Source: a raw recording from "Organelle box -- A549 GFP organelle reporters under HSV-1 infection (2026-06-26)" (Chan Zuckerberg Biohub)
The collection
Live A549 human lung adenocarcinoma cells, each well carrying one GFP-tagged organelle marker, left uninfected or given mCherry-tagged herpes simplex virus 1 (HSV-1) at MOI 3, and imaged by spinning-disk confocal every 3 h. For this marker there are 32 infected fields (wells B6, C6) and 9 uninfected fields (well A6). Fields of one well may overlap and are not independent replicates.

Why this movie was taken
It is one infected field among many, not chosen for what it shows, and may be uneventful. Top left: GFP-tagged CLTA, a marker for clathrin-coated vesicles (maximum projection, which may not span the cells' whole depth). Top right: label-free phase reconstructed from brightfield, one plane. Bottom left: the virus's mCherry, which fills infected cells, one plane. Bottom right: Hoechst (DNA), one plane. Seven frames, at 0, 3, 6, 9, 12, 15 and 18 h after virus was added; 0.352 µm per pixel. Contrast is fixed, with gamma 0.7 for fluorescence; the brightest parts can saturate. Bleaching, drift and focus are uncorrected. Cells can move, divide or detach unseen between frames.

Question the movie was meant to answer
Do the clathrin marker, cell shape, nuclear DNA and viral mCherry signal change over 18 h after virus is added, and if so when and in which cells?

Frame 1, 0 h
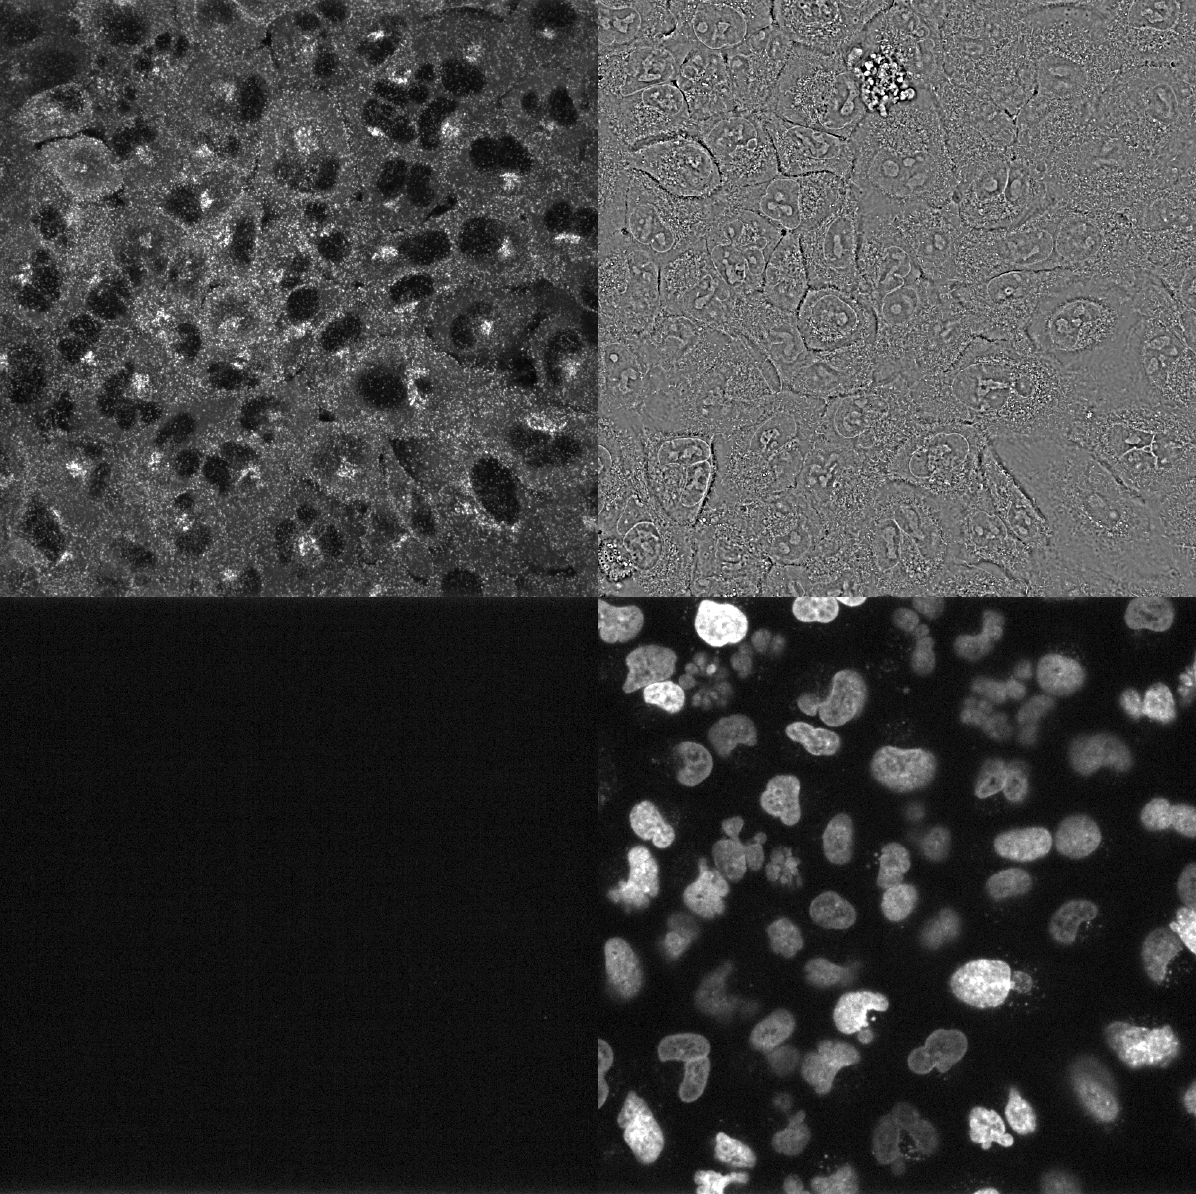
These A549 cells form a nearly confluent epithelial sheet, and their clathrin light chain A (CLTA) marks two working sites of membrane traffic. Fine puncta scattered through each cell are probably plasma-membrane coated pits and endocytic vesicles, while the dense clusters beside many nuclei fit clathrin on the trans-Golgi network and endosomes, where coats sort cargo. The nuclei exclude the marker, and the few puncta over them probably lie above or below in the projection.

HSV-1 tests this system because, from other work, its capsids deliver DNA to the nucleus, where replication compartments displace host chromatin, and its new particles later acquire envelopes from trans-Golgi or endosomal membranes. The mCherry should report when each cell begins expressing viral genes.

At 0 h no cell shows mCherry above background, as expected before viral expression; this cannot tell us which cells have taken up virus. The cells are flat and spread, with nucleoli visible in phase, apart from a granular clump that is probably a dead cell. Many nuclei are already lobed, multi-part or accompanied by micronucleus-like bodies, and Hoechst brightness varies widely. These irregularities probably reflect earlier faulty divisions and differences in DNA content or focal height, so nuclear shape alone cannot later be credited to infection.

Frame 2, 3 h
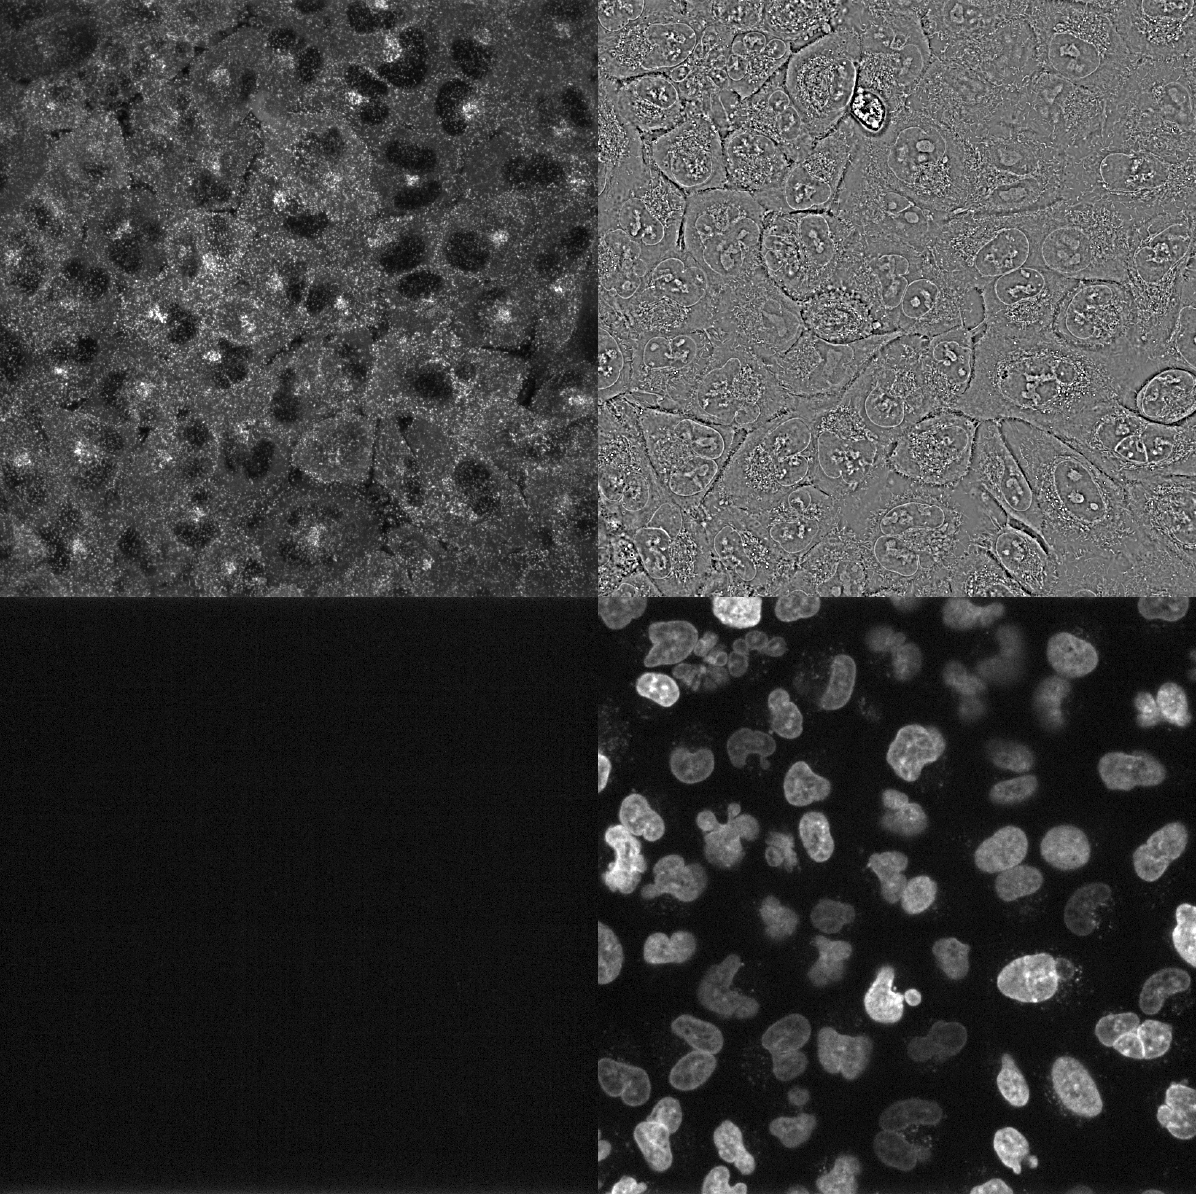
The infection remains silent by the mCherry readout: no cell rises above background, so viral expression has not yet produced detectable reporter. Capsids may already be delivering DNA to nuclei, but nothing here shows it.

The cells keep their membrane traffic organised, with CLTA still in fine puncta and clusters beside the nuclei. Some clusters look smaller or dimmer, a change too slight and uneven to assign to infection. The sheet stays attached, although several cells have more sharply defined borders and small gaps from their neighbours, probably through ordinary movement and slight contraction.

In many nuclei Hoechst now outlines the rim and a coarser chromatin network. Early viral reorganisation is possible, but phase also shows sharper nuclear envelopes, so a focus shift is at least as likely. Lobed nuclei and micronucleus-like bodies persist, supporting their origin before infection. A compact, refractile body now lies near the former granular clump, perhaps its remnant or another rounded cell.

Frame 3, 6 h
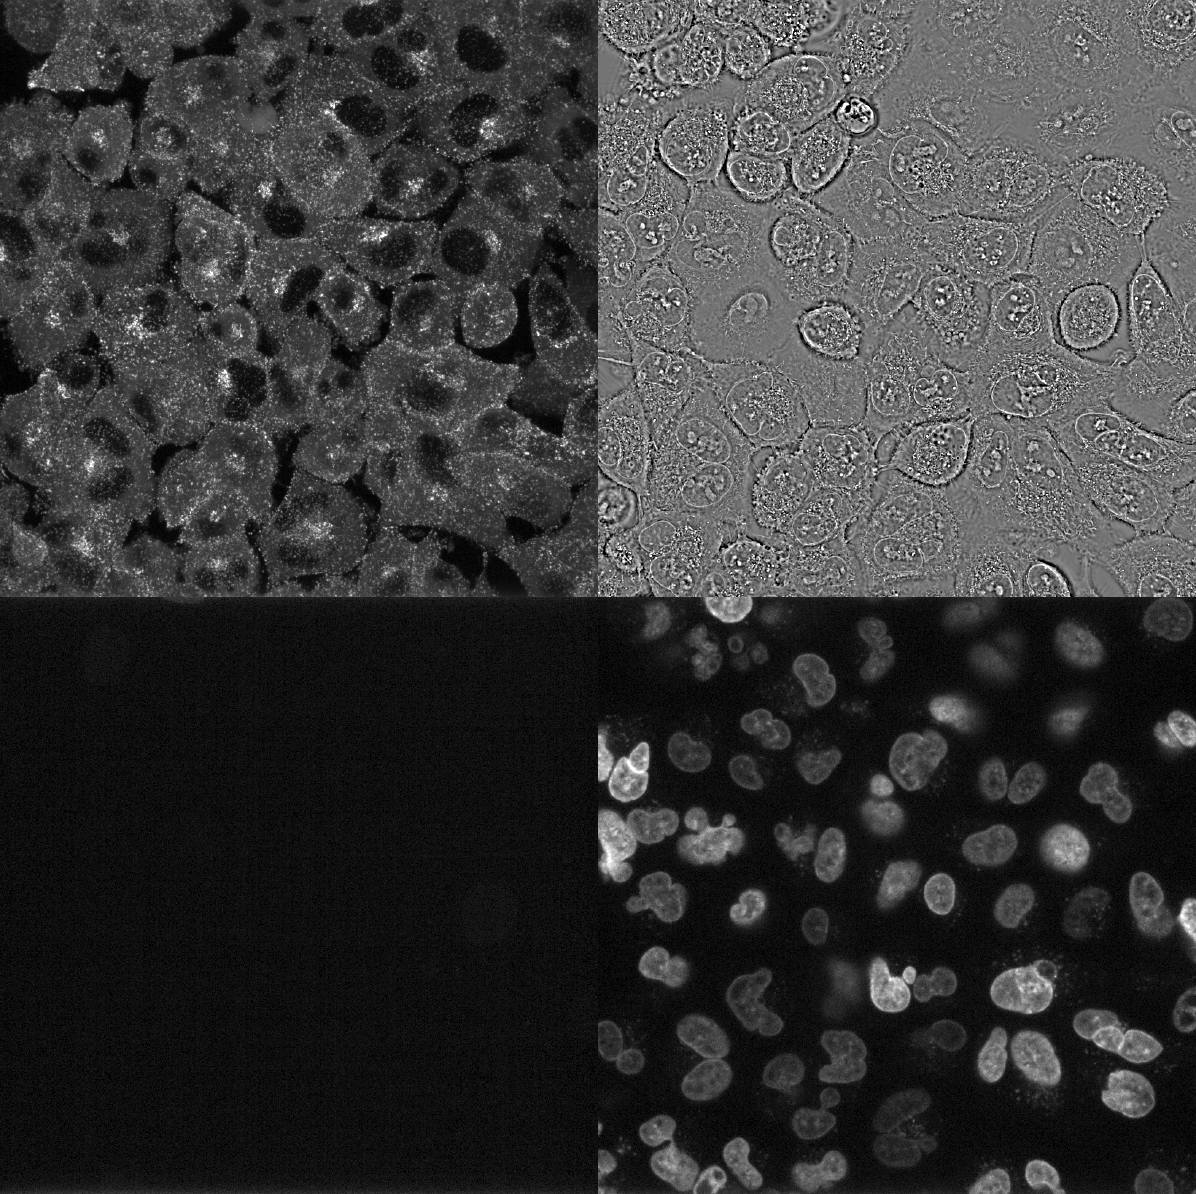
Viral gene expression is reaching detection in at least four cells, not yet in the sheet at large. The strongest is cut by the upper border. Fainter haze fills a rounded cell with a dim nucleus, already sharply outlined at 3 h, another cell near the top-left corner with a multi-part nucleus, and a cell at the right edge. Cells without mCherry may still be infected below detection.

Host chromatin is beginning to move outward. The right-edge positive nucleus has the clearest bright Hoechst rim around dark lobes, as expected if replication compartments are opening inside it, and nuclei with a distinctly brighter rim have risen from about 4% to about 20%. Most of these lack detectable mCherry, so the shift may run ahead of the reporter. Uninfected nuclei of the same marker stay filled, at 0-5% throughout, so focus is unlikely to be the whole cause.

The wider sheet is losing cohesion: many cells have pulled in their margins and several look compact and thick-edged in phase, although open gaps are still only about 1% of the field. Uninfected sheets spread and close their gaps at this age, so ordinary contraction is a poor explanation; early infection, or a response to the added virus, is more likely. CLTA still marks puncta and juxtanuclear clusters, at no lower density than before, so clathrin sorting sites remain organised.

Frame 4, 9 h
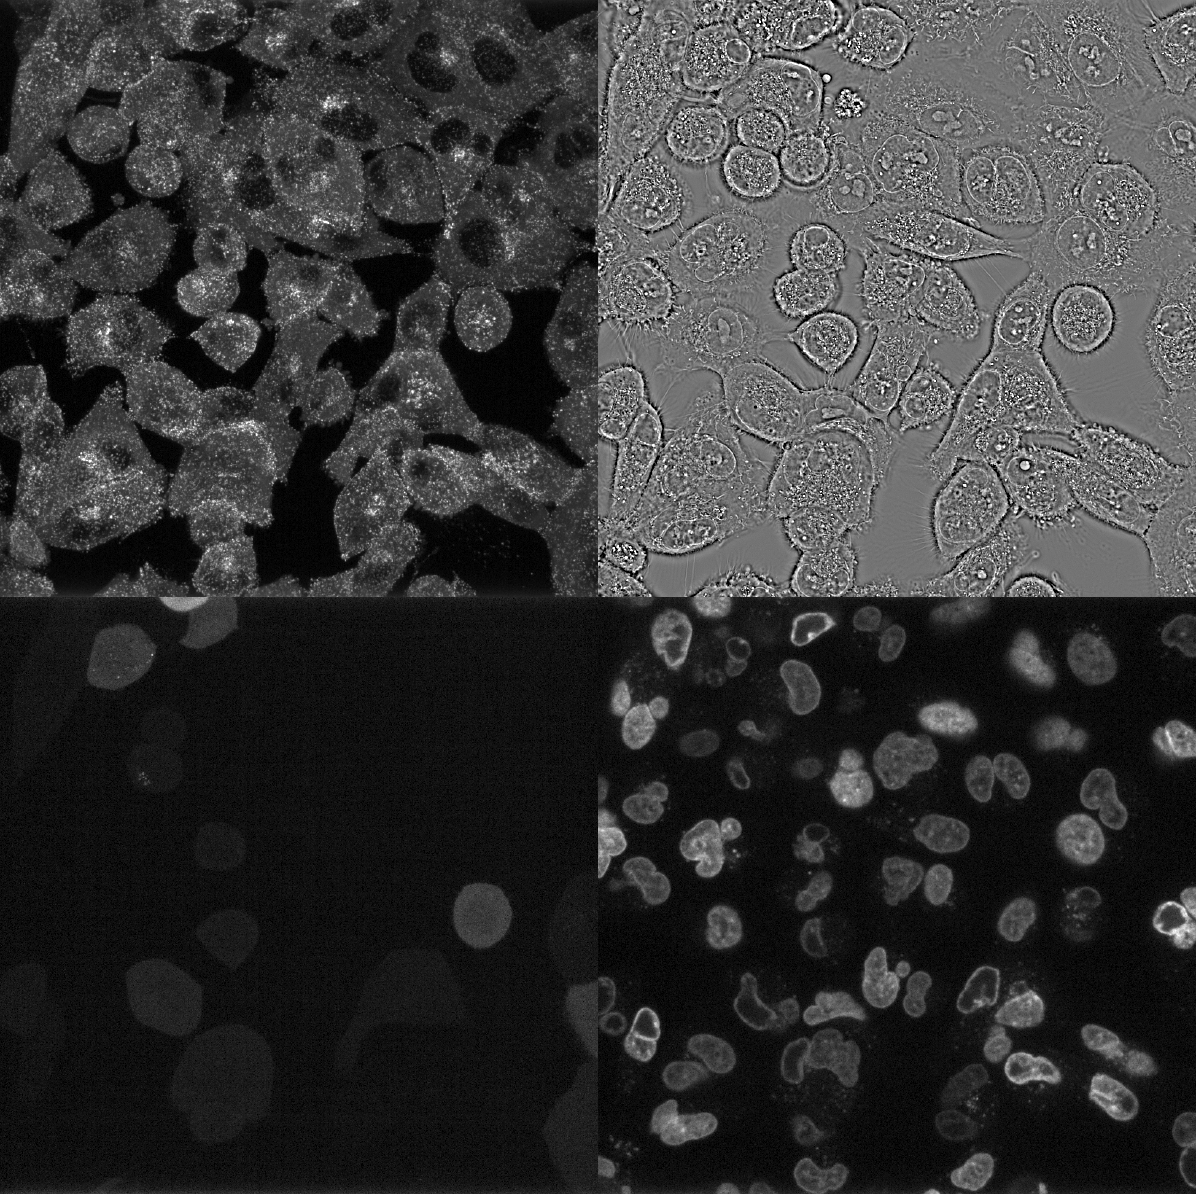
Viral gene expression has now switched on in roughly eighteen cells, but out of step: some carry clear mCherry and others only a haze. Both faint interior cells of 6 h, the rounded one and the one with the multi-part nucleus, are now plainly positive. Two cells already hold small bright mCherry spots, that multi-part-nucleus cell and a dim, small rounded cell below it; the dim cell shows that spots do not require strong expression. They may be protein aggregates or reporter caught in endosomes or lysosomes.

Host chromatin is being displaced in many expressing cells. Hoechst has gone from filling the nucleus to a thin rim around a dark interior, as expected if viral replication compartments are expanding inside. This pattern largely tracks mCherry and neighbouring nuclei stay filled, so focus alone cannot explain it. A few hollow nuclei show little or no mCherry, perhaps because the reporter lags.

The sheet has broken into islands as cells retract and round up, leaving spiky margins; cell-free area has jumped from about 1% to 13% of the field. Some rounded cells lack detectable mCherry, whereas the mostly negative upper-right cells stay flat with CLTA beside their nuclei. In several positive cells CLTA is scattered rather than clustered, perhaps through Golgi and endosome dispersal, though rounding also stacks puncta in projection.

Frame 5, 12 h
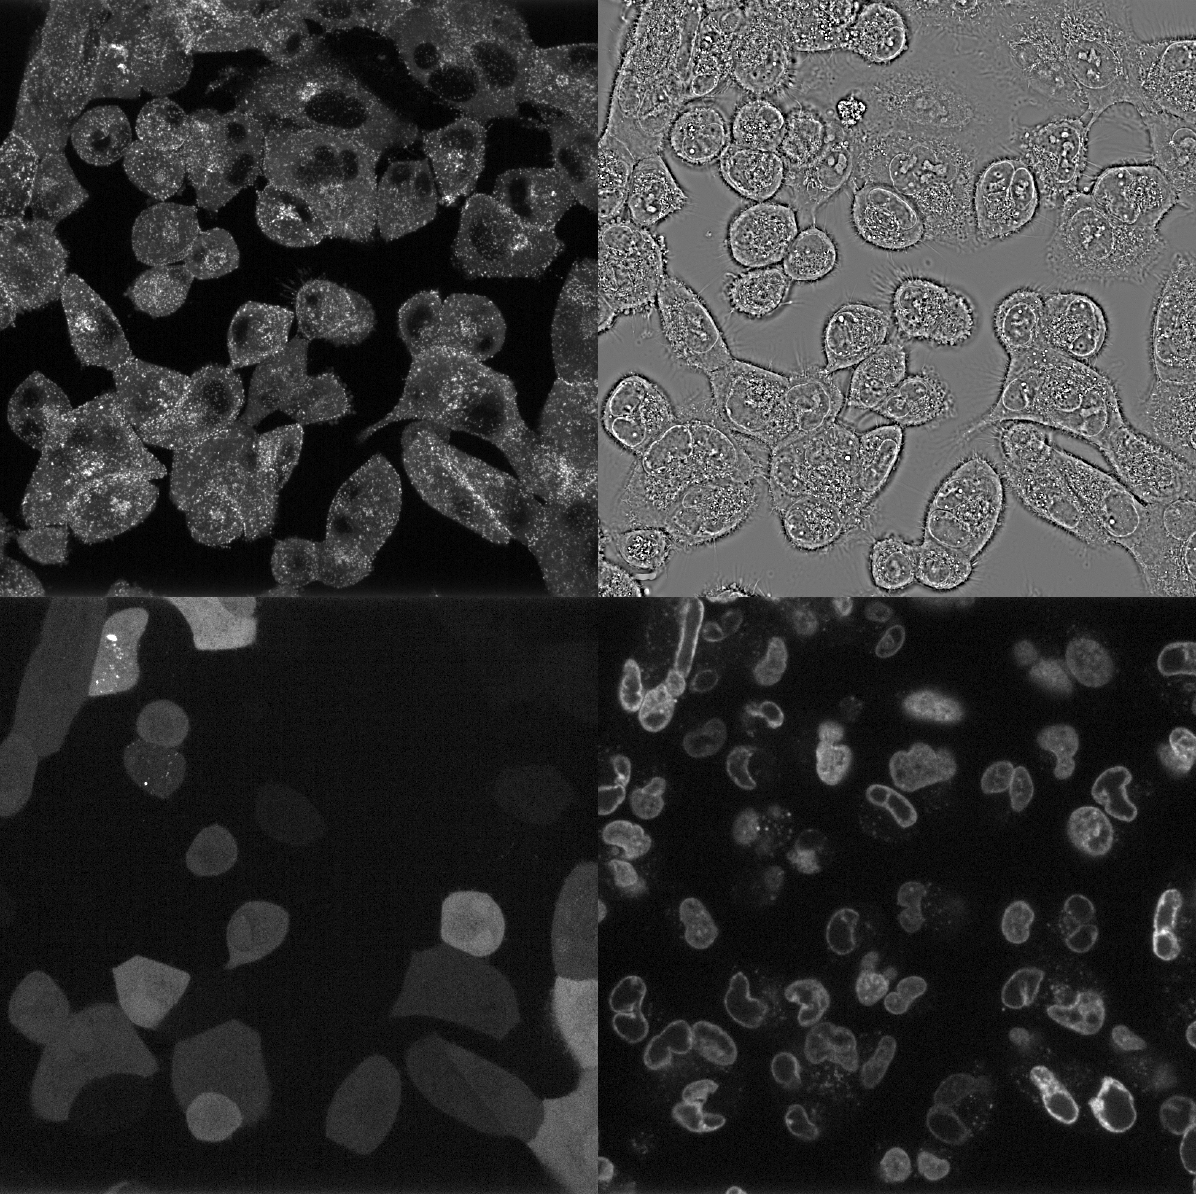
Viral expression is both spreading and intensifying: about thirty cells now carry mCherry, up from roughly eighteen, and most earlier positives are brighter. The widely differing levels still suggest staggered starts. The two spotted cells near the top-left keep intense mCherry spots, brighter in the strongly expressing one, perhaps aggregated protein or reporter collected in endosomes or lysosomes.

More nuclei show Hoechst pressed into rims or crescents around dark interiors, consistent with growing replication compartments. One newly compact cell already has a hollow nucleus with only faint mCherry, supporting a lagging reporter.

Retraction now reaches the upper-right cells, where some have pulled in, and cell-free area has grown to about 23% of the field, while mCherry-negative neighbours with filled nuclei remain flat. Some rounded cells are still negative, so rounding alone does not identify expression.

Compact CLTA clusters have thinned to about half their starting density per cell area, which supports the dispersal suspected at 9 h; uninfected sheets of the same age keep theirs. The change is uneven: that faintly positive cell keeps a cluster and several stronger ones keep loose ones, while others carry only scattered puncta. The puncta lining cell contacts probably reflect overlapping membranes.

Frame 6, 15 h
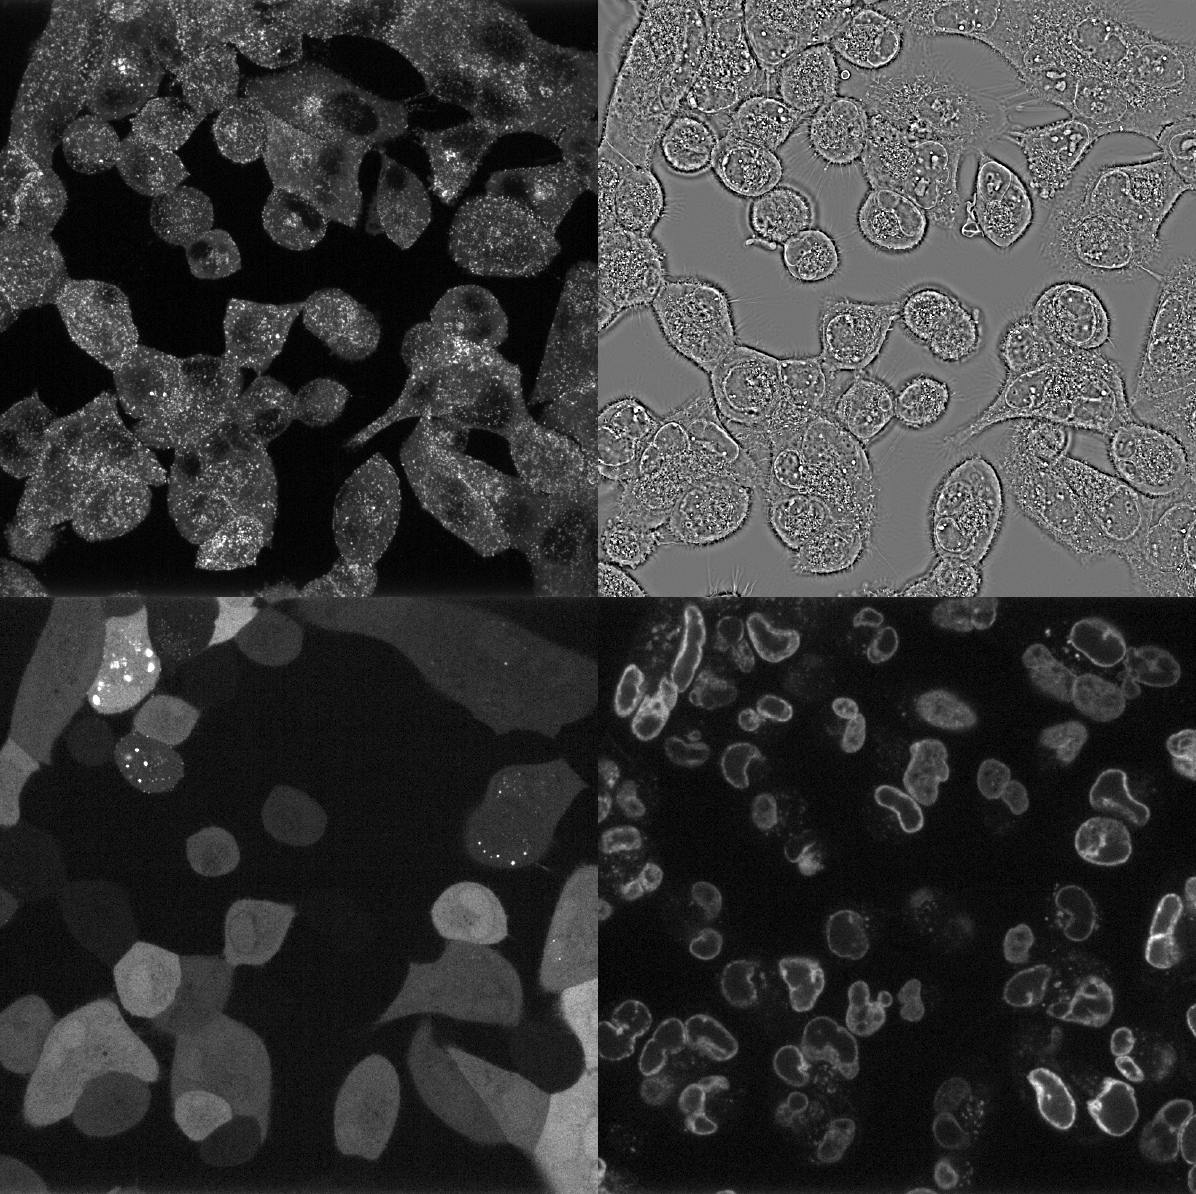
Viral expression has reached most of the sheet: roughly forty cells carry mCherry, up from about thirty, with new faint positives beside brightening older ones. These may be late starters or second-round infections; the movie cannot separate them.

In the flat upper-right area, neighbouring cells have probably fused. At 12 h a positive cell with a hollow nucleus met a much fainter cell at a clear border; now one even mCherry level spans several nuclei, CLTA shows no boundary, and clathrin-rich membranes pool between the nuclei. Virus-driven membrane fusion would explain this, with nuclei in one cytoplasm ranging from rim-outlined to filled. Elsewhere, the upper-centre mCherry-negative cells keep filled nuclei.

CLTA dispersal continues. At the right, two touching cells now share similar mCherry: the lower, negative at 12 h, has lost its juxtanuclear cluster and carries puncta throughout as expression rises and its chromatin moves to the rim, whereas the upper, positive earlier, keeps a cluster. A newly faint-positive cell at the left also loses its cluster while rounding, and a negative cell near the pair keeps a compact one. Trans-Golgi and endosomal membranes are probably scattering, at a pace not set by mCherry level alone.

mCherry spots have enlarged in both spotted cells near the top-left and appeared in others, including the right-hand pair, consistent with progressive aggregation or lysosomal accumulation.

